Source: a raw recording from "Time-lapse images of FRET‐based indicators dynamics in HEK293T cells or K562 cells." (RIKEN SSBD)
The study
Clustered protocadherins are cell-surface adhesion proteins involved in neuronal self-recognition. Live human HEK293T cells expressing donor- or acceptor-tagged mouse protocadherins were mixed and imaged 24 h later. The collection compares original with optimized linkers, and matched with mismatched protocadherin pairs, by acceptor photobleaching.

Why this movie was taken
It is one of several recordings of a mismatched pair with optimized linkers. One population carries γB2 with the donor mTurquoise2 in EC1; the other carries a chimera (γB2 with EC2-EC3 from γA3) with the acceptor Venus in EC5. Both lack the intracellular domain. Top, cyan: donor, 405 nm excitation. Bottom, yellow: acceptor in the same field, excited directly at 515 nm, so not a FRET channel. Single confocal plane, 27.6 x 7.2 µm, 0.046 µm per displayed pixel; 60 frames about 1.04 s apart, 0 to 61.3 s. Between frames 10 (9.3 s) and 11 (10.4 s) a brief 515 nm pulse was aimed at an undrawn 2.8 µm circle, centred about 73% from the left and 46% from the top of each panel. In this assay, donor brightening in that spot would indicate FRET. Lightly smoothed, fixed contrast, no drift or fading correction; the brightest pixels in both channels saturate.

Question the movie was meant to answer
Does donor signal at the contact change when the acceptor is bleached, and if so where and when?

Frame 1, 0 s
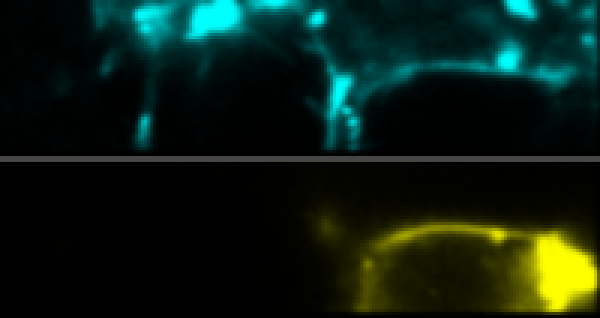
Two HEK293T cells meet here, each displaying a different protocadherin. In other work, clustered protocadherins on facing membranes bind head-to-tail through EC1-EC4: EC1 packs against EC4, giving affinity with little selectivity, and EC2 against EC3, which generally enforces the match (PMC5001838). The chimera's γA3 EC2-EC3 faces γB2's own EC2-EC3, so this pair should bind poorly, although its EC1 and EC4 still match. A bound antiparallel pair would bring mTurquoise2 in EC1 near Venus in EC5, allowing FRET. Bleaching Venus tests this: any donor it was quenching should brighten.

Before the pulse, the donor and acceptor cells face each other along one arc. γB2-mTurquoise2 traces it as a thin, fairly dim line, no brighter than the donor cell's nearby outline, so the donor is not gathered at the contact. Venus marks the matching acceptor cell edge, with the planned bleach spot on it, and is nearly twice as bright there as along the acceptor cell's flank. That could mean enrichment, or simply a membrane standing upright in the focal plane. The overlap shows apposition at optical resolution, not binding; endogenous adhesion molecules could hold the cells together. The donor cell also extends thin processes, some beside the acceptor cell's flank. Its saturated clumps, and the large Venus mass in or beside the acceptor cell, are probably intracellular or folded-membrane pools; clipping makes them unsuitable for measuring small changes. This frame is the baseline and cannot itself reveal FRET.

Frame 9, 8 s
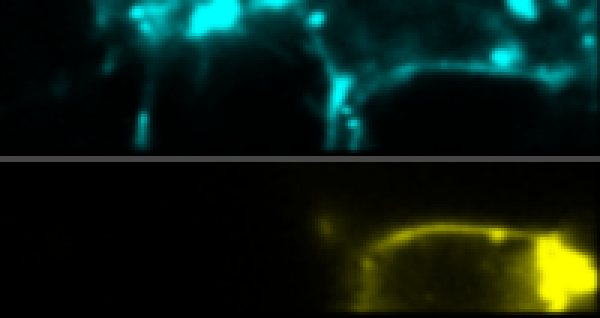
The contact holds steady through this pre-pulse stretch. The two membranes keep the same curve, and γB2-mTurquoise2 at the planned spot shows only small, shifting unevenness, about 2 to 3% from frame to frame, with no sustained rise. Venus along the acceptor cell's edge stays continuous, so the acceptor to be bleached is still in place. A steady donor line says nothing yet about binding, because quenched and unquenched donor can both look stable; it sets the background variation that a rise after the pulse must exceed.

The donor cell is not static elsewhere. Its bright clump beside the contact shifts by about 0.2 µm toward the planned spot and about 0.1 µm into the cell, mostly in the first few seconds, and turns broader rather than tighter. The beads in the processes along the acceptor cell's flank also rearrange slightly. Vesicle movement or membrane ruffling probably explains both, though small focus changes could contribute. If the clump kept moving that way, it could bring donor into the spot and mimic dequenching.

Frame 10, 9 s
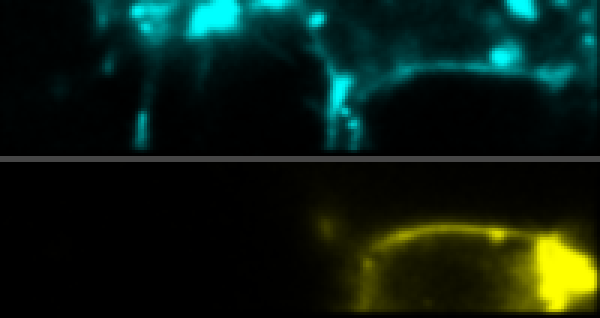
The contact does not visibly change in this last second before the pulse, so this is the final reference for the bleaching test. γB2-mTurquoise2 still follows the arc at the planned spot. A faint bead there at 8 s now looks like a short, smeared stretch, a difference no larger than the earlier flicker, so it does not show donor gathering or being unquenched. Venus remains continuous along the acceptor cell's edge, still available to be bleached.

The donor cell's bright clump beside the contact creeps on toward the spot, but by less than 0.1 µm in this second, and its near edge still lies well outside the bleach circle, so it cannot yet carry donor in. Membrane proteins probably keep diffusing within both surfaces, but an unchanged line cannot show that exchange, nor whether any γB2 is bound to the chimera. A convincing FRET response would be a donor rise where Venus falls, beginning with the next frame and exceeding this background variation.

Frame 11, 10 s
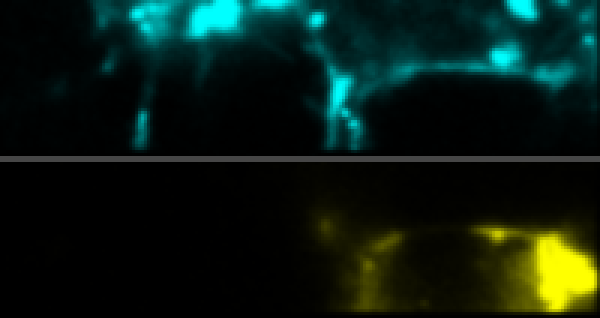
The pulse has destroyed Venus fluorescence along part of the acceptor cell's membrane, but the facing γB2-mTurquoise2 does not brighten. Between the last two frames, Venus drops to under a tenth along about 3 µm of the arc, close to the planned spot size, and the fringe of the pulse dims the stretches beside it too. The faint haze inside the cell also falls sharply. The chimera itself probably remains in the membrane with a dark chromophore, since the donor cell's matching edge keeps its position. Venus persists on both sides, including the bead beside the gap, so lateral mixing has not yet refilled it.

Opposite the gap, the donor line changes by no more than 2 to 4%, about the size of its earlier flicker, and the nearby clump has not moved in. The assay can do far better: in matched-pair recordings from the same collection, γB2 facing γB2 or chimera facing chimera, donor at the bleached contact rises about 20 to 40% in the first frame after the pulse. Any FRET here is therefore much smaller, as expected if few mismatched pairs bind, though a rise of a few per cent could hide in the noise or among unpaired donor.

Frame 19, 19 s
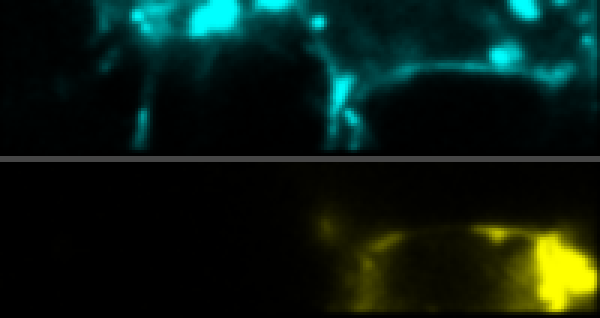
The chimera in the acceptor cell's contact membrane does not exchange measurably nine seconds after the pulse, while Venus just inside the cell does partly return. The dark stretch keeps its full width, and its trace of Venus, about 5 to 8% of the starting line, is no larger than was left right after bleaching. Behind it, the haze that the pulse dimmed roughly doubles as signal deeper in the cell stays flat or declines, so a mobile pool is mixing there, probably intracellular chimera or out-of-focus membrane. Free membrane proteins often cross a few micrometres in seconds to tens of seconds, so the contact pool looks held back. Crowding, cis assembly or other attachments could do this. Binding to γB2 is not shown: gaps in matched-pair recordings persist just as long.

The facing γB2-mTurquoise2 shows no sustained brightening. Dequenching should be immediate and last while Venus stays dark, yet the donor line averages within about 2% of its earlier level. This strengthens the reading of little or no detectable FRET.

Along the acceptor cell's flank, one donor bead merges with the bright clump by about 14 s, separates again, and by 17 to 19 s lies against the lower bead, probably through membrane flexing or vesicle traffic rather than a FRET change.

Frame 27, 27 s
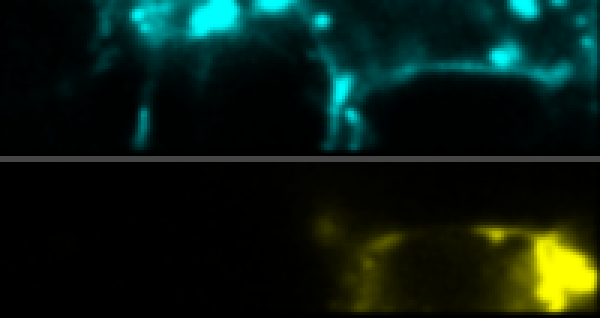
The contact remains in the same state: about 17 s after the pulse, the acceptor cell's membrane is still dark over roughly 3 µm, and the facing γB2-mTurquoise2 has neither brightened nor faded beyond its flicker. Neither edge of the Venus gap has moved inward. A membrane protein diffusing at about 0.1 µm²/s would typically travel more than a micrometre in that time, so much of the chimera near the gap is probably slow or held in place. Its missing intracellular domain makes direct anchoring through that region unlikely, leaving cis assembly, crowding or confinement in the narrow cleft as possible causes. Losing that domain need not free a protocadherin: a matched γB4 without it builds ordered arrays at contacts between HEK293 cells (PMC11830823), though no such array can be seen here.

The unchanged donor line adds to the evidence for little or no detectable FRET in this mismatched pair. Along the acceptor cell's flank, the paired donor beads round up into one shorter body, and the clump above becomes slightly smaller, probably as thin processes flex or shift focus. Venus was not bleached there, so this is not dequenching.

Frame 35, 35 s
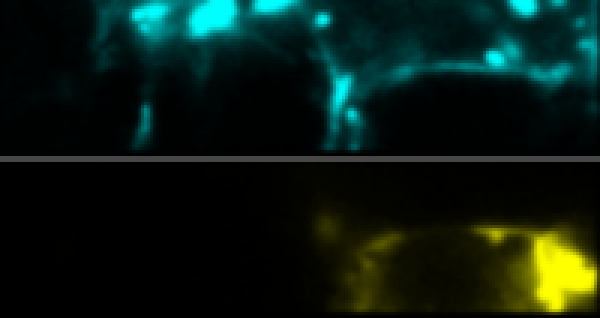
The contact still gives no FRET response about 25 s after the pulse: γB2-mTurquoise2 facing the dark stretch stays within its earlier flicker, and Venus has not visibly refilled the roughly 3 µm gap. That extends the evidence that much of the chimera nearby is slow or confined.

The clearest change is in the donor cell's clump beside the contact. It gradually resolves into two bodies, mostly after about 31 s: a compact, bright bead and a dimmer one farther from the spot. They are probably neighbouring vesicles or membrane folds moving apart, although a slight focus change could also separate them. The bright bead shifts a few tenths of a micrometre toward the bleached stretch but stays outside it, so it has not added donor signal there.

Far from the acceptor cell, other donor beads also regroup. With no Venus beside them, this shows that γB2-bearing membrane can redistribute locally without any change in FRET.

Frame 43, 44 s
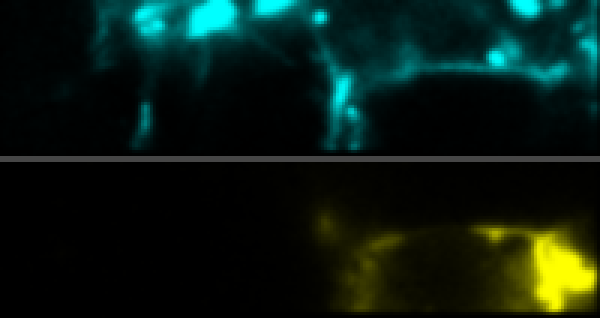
The donor cell's membrane is remodelling at the edge of the bleached stretch, while the contact itself still shows no FRET response. Where the arc bends down toward the acceptor cell's flank, a faint haze of γB2-mTurquoise2 begins to sharpen by about 41 s. By 43 to 44 s it forms a short hook running from the contact line about a micrometre into the donor cell. This is probably a membrane fold, or a tubule or vesicle beside the surface, coming into the focal plane; its direction of travel cannot be told.

It is unlikely to be dequenching, which should have begun at the pulse, over 30 s earlier, and followed the darkened Venus rather than extending into the donor cell. Along the middle of the gap, the donor line stays within its flicker.

Venus remains at no more than a trace there 34 s after the pulse, with neither gap edge clearly moving inward, so the chimera's slow exchange persists. The donor bead beside the spot has stopped approaching.

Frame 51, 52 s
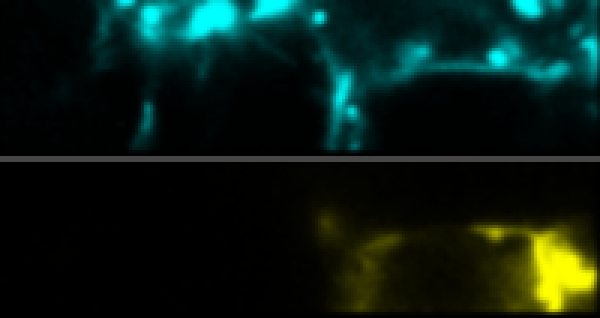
The donor cell gathers γB2-mTurquoise2 into a compact bead just inside the edge of the bleached stretch, but the contact itself still shows no FRET response. The hook seen at 44 s is vague at 45 s. By 47 s a bead appears at its inner end and grows until about 50 s, by when it has already stretched into a blunt rod leading back toward the contact line; the rod then fades to about a third by 52 s. Such a quick rise and fall fits a vesicle or membrane tubule crossing the focal plane or changing shape; the images cannot separate uptake, delivery or simple folding. No Venus accompanies it, so there is no sign of fluorescent chimera travelling with this γB2, although bleached chimera would be dark.

The bead falls just within the nominal bleach circle, where averaging donor over the whole circle gives a late, false rise of more than half by 50 s. The contact line in mid-gap stays within its flicker, and about 42 s after the pulse Venus there remains a trace, extending the evidence that chimera at the contact exchanges very slowly, if at all.

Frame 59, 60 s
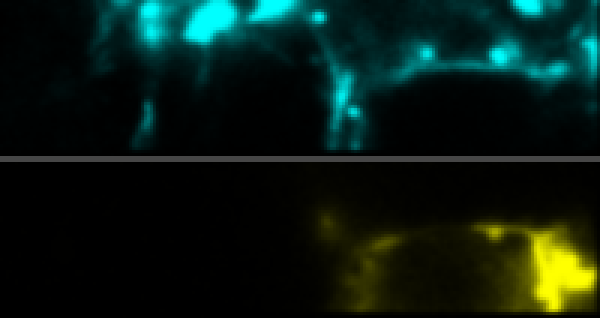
The donor cell gathers γB2-mTurquoise2 back into a compact bead just inside the bleached stretch, while the contact still gives no visible FRET response 50 s after the pulse. The blunt rod rounds up and brightens by 54 s as its bright end shifts about 0.4 µm toward mid-gap. The bead then stays within about 0.6 µm of the contact line, losing over a third of its signal by 60 s. Its persistence makes a vesicle simply passing through the focal plane less likely; a docked vesicle or stable membrane fold probably fits better. It lies within the nominal bleach circle, so a whole-circle average still reads about 50% high from this late, local gain.

The mid-gap donor line remains close to its starting level, and Venus there is still a trace, with no inward movement of either edge. The sustained lack of dequenching fits weak trans pairing between γB2 and the chimera, set against the prompt 20 to 40% rise in matched-pair recordings, but cannot exclude a small response or bound pairs with poor FRET geometry.

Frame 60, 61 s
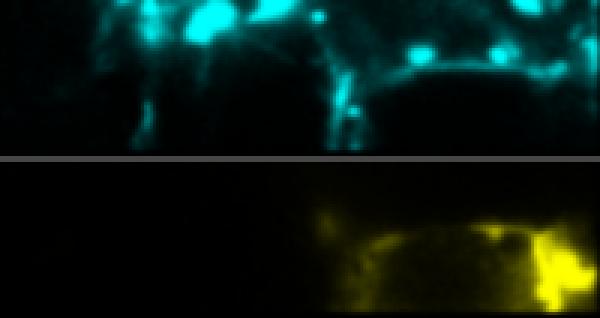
The donor cell's bead near the edge of the bleached stretch abruptly enlarges in this last second, while the contact still gives no visible FRET response. The γB2-mTurquoise2 bead becomes brighter and about half again as wide, and its centre shifts roughly 0.3 µm away from mid-gap. Neighbouring donor structures do not brighten with it, so more γB2-bearing membrane has probably entered the focal plane there, by a fold reorienting or a second vesicle arriving. With no later frame, its persistence is unknown. A whole-circle average would end with a false donor jump, 51 s after the pulse.

The mid-gap donor line stays within its flicker, and Venus still has only a trace across roughly 3 µm. Over the whole recording, then, bleaching the chimera's Venus produced no visible dequenching at the contact, consistent with weak mismatched pairing. The late donor gains reflect local membrane remodelling in the donor cell; a small FRET response remains possible.

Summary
Clustered protocadherins recognise one another when EC1-EC4 on facing cells bind antiparallel. Here γB2-mTurquoise2 on the donor cell faces a chimera whose γA3 EC2-EC3 should fit poorly. From 0 to 9 s the two membranes follow the same arc, with no gathering of donor there. By 10 s the pulse has darkened Venus along about 3 µm of the acceptor cell's edge, but the facing donor line does not brighten, then or later. Venus along the gap stays at about 5% of its starting line to 61 s, with both edges fixed, so hardly any fluorescent chimera enters. The haze just inside the cell does partly refill, roughly doubling within 10 s.

The donor cell keeps remodelling. Its clump beside the contact resolves into two bodies after about 31 s. A γB2-rich hook appears at the gap edge by 43 to 44 s and a bead by 47 s; it stretches into a rod by 50 s, fades by 52 s, rounds up again by 54 s and enlarges at 61 s. These changes probably reflect vesicles or membrane folds.

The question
The donor at the bleached contact does not detectably change. Over the first ten seconds after the pulse, γB2-mTurquoise2 along the line stays within about 3% of its earlier level, against frame-to-frame flicker of 2 to 3%. The key comparison is 9.3 s with 10.4 s, when Venus falls by more than nine tenths. The same assay works in matched pairs: in three recordings of γB2 facing γB2 or chimera facing chimera, donor rises about 20 to 40% in the first frame after the pulse, while two other recordings of this mismatched pair change by only a few per cent. Donor does increase near the gap edge, most clearly from 47 s, lifting a whole-circle average by up to 75%, but too late and too local for dequenching. This fits weak mismatched binding. A response of a few per cent could still be hidden by noise, unpaired donor or gradual fading.

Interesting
1. The chimera at the contact hardly exchanges although it lacks its intracellular domain, while the haze behind it does. Cis assembly or confinement in the cleft may hold it; a matched γB4 without that domain forms ordered arrays between HEK293 cells (PMC11830823). Binding across the contact is not the obvious cause, because the gap persists equally in matched and mismatched recordings. The persistent gap is clear, though Venus fading, about a fifth elsewhere in this cell, could mask slight recovery; the cause is uncertain. Compare recovery at contacts and free membrane, using cis-interaction mutants.

2. The donor cell forms a γB2 bead at the edge of the bleached stretch. It could be an endocytic structure, a delivered vesicle or a fold. Its appearance is clear, its identity is not, and light-induced remodelling is possible. Missing Venus does not exclude uptake of chimera, because bleached molecules would be dark. Use z-stacks, endocytic markers, a bleach-independent acceptor tag and sham pulses.

3. The membranes stay closely matched without evident FRET. Endogenous adhesion or simple crowding may keep them together. Apposition is clear at optical resolution; its cause is a guess. Test by removing calcium, depleting N-cadherin and measuring the gap by electron microscopy.

